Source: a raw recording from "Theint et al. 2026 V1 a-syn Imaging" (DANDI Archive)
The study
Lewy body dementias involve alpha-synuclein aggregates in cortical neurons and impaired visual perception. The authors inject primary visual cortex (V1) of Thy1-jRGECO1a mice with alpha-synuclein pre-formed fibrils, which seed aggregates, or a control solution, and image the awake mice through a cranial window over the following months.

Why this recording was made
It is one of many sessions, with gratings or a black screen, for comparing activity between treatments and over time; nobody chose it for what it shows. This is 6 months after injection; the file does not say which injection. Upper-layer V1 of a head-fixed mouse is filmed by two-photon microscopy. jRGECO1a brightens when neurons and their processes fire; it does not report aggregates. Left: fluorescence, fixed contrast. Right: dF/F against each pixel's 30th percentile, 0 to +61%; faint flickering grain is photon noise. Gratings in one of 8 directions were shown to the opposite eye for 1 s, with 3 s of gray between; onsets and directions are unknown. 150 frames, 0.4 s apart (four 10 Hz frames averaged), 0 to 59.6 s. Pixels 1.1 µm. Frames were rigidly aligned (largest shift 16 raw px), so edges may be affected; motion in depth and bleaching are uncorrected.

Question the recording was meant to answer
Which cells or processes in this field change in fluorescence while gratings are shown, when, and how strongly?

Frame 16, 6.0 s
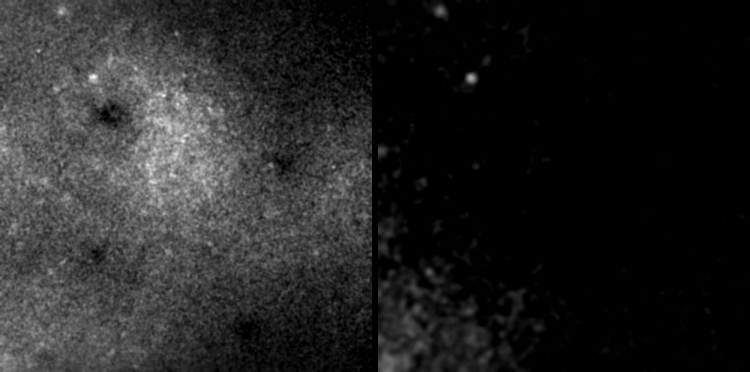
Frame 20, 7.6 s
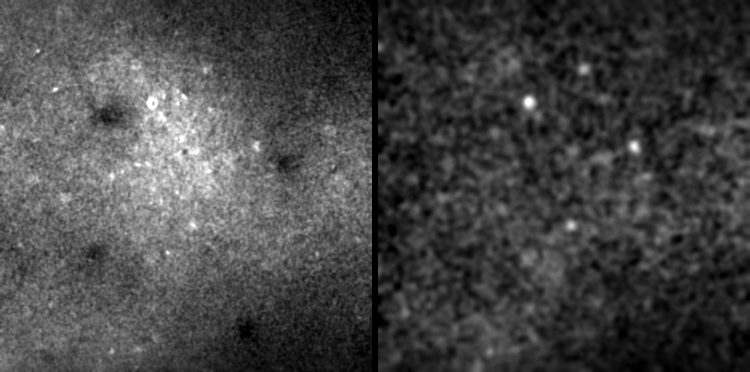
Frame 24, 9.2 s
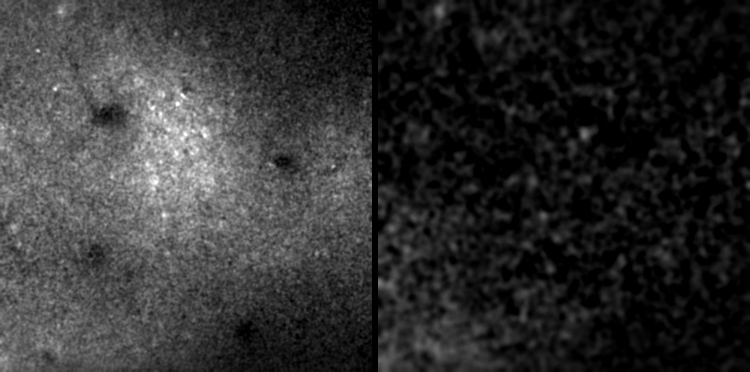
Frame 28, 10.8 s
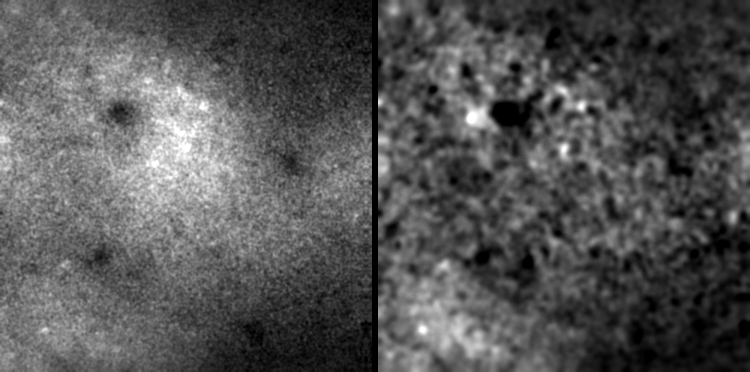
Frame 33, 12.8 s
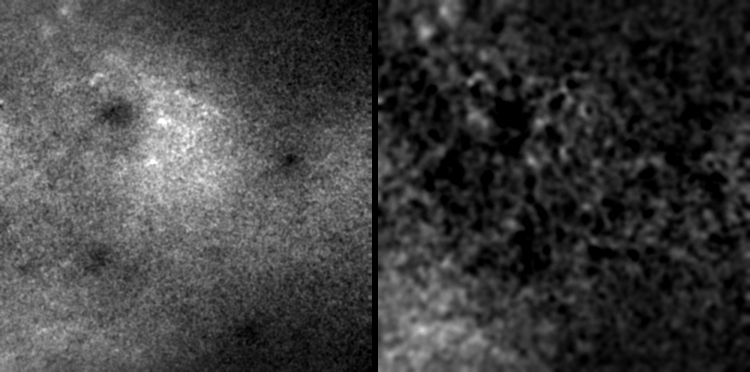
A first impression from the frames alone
The most regular event is a field-wide drop, not a rise: the neuropil falls at nearly the same phase of each 4 s cycle. Seen: broad falls or lows at 6.0, 14.4, 18.0, 22.0, 26.0, 30.4, 34.0, 38.0, 42.4, 46.0, 50.8, 54.0 and 58.0 s. Modulo 4 s these lie at about 2.0-2.8 s, roughly 1 s after the central soma's usual peak phase (0.8-1.2 s). Several go from broadly raised to almost nothing above baseline within one to three 0.4 s frames, and the dips are deeper than the rises (about -5% against +3% on average). Inference: this could be a shared end of input with post-stimulus suppression below the gray-screen level. Alternatives are blood absorption about 1 s after activation, or additive screen light entering the detector. The three predict different behaviour inside vessel lumens and in unlabelled tissue.

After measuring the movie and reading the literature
Field-wide dimming recurs with each grating cycle
In three of four recordings with gratings and neither of two with a black screen, the diffuse glow of nerve fibres in visual cortex dips by a few percent below its gray-screen level once per 4-second stimulus cycle, while compact bright spots keep their brightness, which points to a short pause in network activity rather than to blood or stray light.

Stimulus times and a calcium-insensitive label are missing, so the tests that would settle the cause could not be run. What follows separates what is seen from what is inferred.

In mouse visual cortex shown one-second gratings every four seconds, the most reliable event in this recording is not a brightening. The diffuse glow of labelled processes dims together across the field. Folded on four seconds it falls to -5.8% and -5.2% of its running mean at 2.0 and 2.4 s and recovers by about 3.2 s (p=0.0002). Measured on held-out cycles the trough is -5.0±1.1%, in 14 of 15 cycles. Against the preceding gray it is -7.5±2.0%, while the rise is 1.6±1.6%. The first reader was right about the event and its phase.

It follows the stimulus cycle in 3 of 4 grating movies (2 of 3 mice) and in neither of 2 black-screen movies; mouse 594 is weak. Falls of similar size do occur with a black screen at random phases, so gratings may simply make an ordinary network down-swing punctual.

Leaked screen light would change all pixels equally; in this movie the change grows with brightness, with an intercept near zero, though a partial additive term in mouse 1019 is not excluded. Blood absorption or a laser dip would dim everything by one fraction. The fractional drop is nearly even, vessel lumens included, so that test cannot separate blood from neuropil seen through scatter. A second can: light loss should lower the contrast of steady bright spots. It does not. In mouse 1019 contrast changes by +1.4±0.6% against -7.0±1.1% around the spots, in 14 of 15 cycles, where an injected 7% loss would have shown in 15 of 15. Mouse 598 at three months agrees (14 of 15). In the main movie the paired test is weaker (11 of 14), but the frame-to-frame slope, 0.11±0.17 where light loss predicts 1, agrees. Falls up to 13% in 0.4 s suit this indicator line's 110-180 ms half-decay. Sharpness holds at the dips. Against this, contrast over all spots in 1019 falls by 1.1±0.6%, so a small optical loss remains possible; gratings do reduce GFP fluorescence in V1.

I infer a mainly neural suppression of ongoing neuropil activity (about 75%). Whether stimulus offset or delayed inhibition triggers it is untested, as is any link with alpha-synuclein.

The source paper could not be opened. The nearest paper I opened reports balanced widefield activation and depression to visual stimulation, but no significant two-photon neuropil depression. This is a new case of a known kind. Practically, neuropil subtraction could carry the dip into cell traces (inference).

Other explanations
1. Blood absorption as main cause (about 10%). FOR: the drop is proportional to brightness (slope -0.082) and lumens dim like the surround; gratings do lower activity-insensitive GFP in mouse V1 two-photon imaging (PMC12119086). AGAINST: spot contrast is kept (firm in 1019 and 598-3mo, weaker per cycle in main); falls of 10-13% in 0.4 s; no vessel-widening index change at the dip (SEM 1.5-2.4% in main, so weak). A small contribution is not excluded.
2. Ordinary network down-swings made punctual by gratings, rather than a distinct suppression (a version of the best reading, not excluded). FOR: similar-sized falls, with spots also spared, occur with a black screen.
3. Return to baseline from raised or anticipatory gray activity (about 10%). AGAINST: trough is below preceding gray and -7.2±1.6% below late gray in main. FOR: only 3 s of gray, so no true rest level.
4. Screen light or additive leak (<3%). AGAINST: scaling with brightness in main. FOR: 1019 has intercept -8 and 598-3mo -4 raw units, so a partial additive or out-of-focus term there remains possible.
5. Laser or detector gain (<2%). AGAINST: spot contrast, phase gradient, no 4 s lock with black screen.
6. Motion in depth (<5%). FOR: this mouse moves. AGAINST: sharpness kept at dips; effect survives exclusion.

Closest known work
Nearest: PMC11002944 (opened), Thy1-GCaMP6s mouse visual cortex. SAME: visual stimulation gave transient widefield calcium activation and depression of similar magnitude (5/5 mice); depression survived hemodynamic correction (shown for microstimulation). DIFFERS: 10 s LED blink, GCaMP6s; in two-photon, visual stimulation did not significantly depress neuropil. LEFT AS NEW: a grating-locked dip of two-photon neuropil within a 4 s cycle, with spot contrast kept, in jRGECO1a.
PMC12119086 (opened): gratings lower GFP signal in V1 two-photon. SAME: decrease to gratings; neuropil and vessel responses alike for GRAB-DA1m. DIFFERS: hemodynamic, activity-insensitive label; GFP peak responses typically an order of magnitude below GCaMP6f.
PMC5519560 (opened): V1 neuropil strongly grating-modulated and coherent over 200 µm. DIFFERS: no undershoot in the passages read.
PMC6181368 (opened): Thy1-jRGECO1a half-decay 110-180 ms; no undershoot in the passages read.
PMC12324220 (opened): awake mouse visual cortex, negatively responding neurons and capillary-flow undershoot after offset; no field-wide neuropil dip in the passages read.

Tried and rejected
- Processing as cause: four-frame averaging makes one cycle exactly 10 frames, and the clip is 60 s of a 150 s session (600 of 1500 raw frames). Neither can create a phase lock; black-screen movies processed identically show none. The dip is present before detrending (-6.2%) and is read from the fluorescence panel, not the dF/F panel. Averaging does blur onset order, and the fixed contrast clips <1% of pixels. The 30th-percentile dF/F display exaggerates the 'almost nothing' look. Single plane: no projection.
- Window selection: held-out test, effect kept.
- Additive light: rejected for main, not fully for 1019.
- Motion: excluded frames, effect stays.
- Bleaching: trough in both halves (-6.7/-6.3, -5.9/-4.1%).
- Vessel dilation index: nothing, but low power.
- Trough scaling with rise: none.
- Timing of large falls alone: significant only in 1019; not relied on.
- Single spots in main: errors of 7-10% each, so pooled.

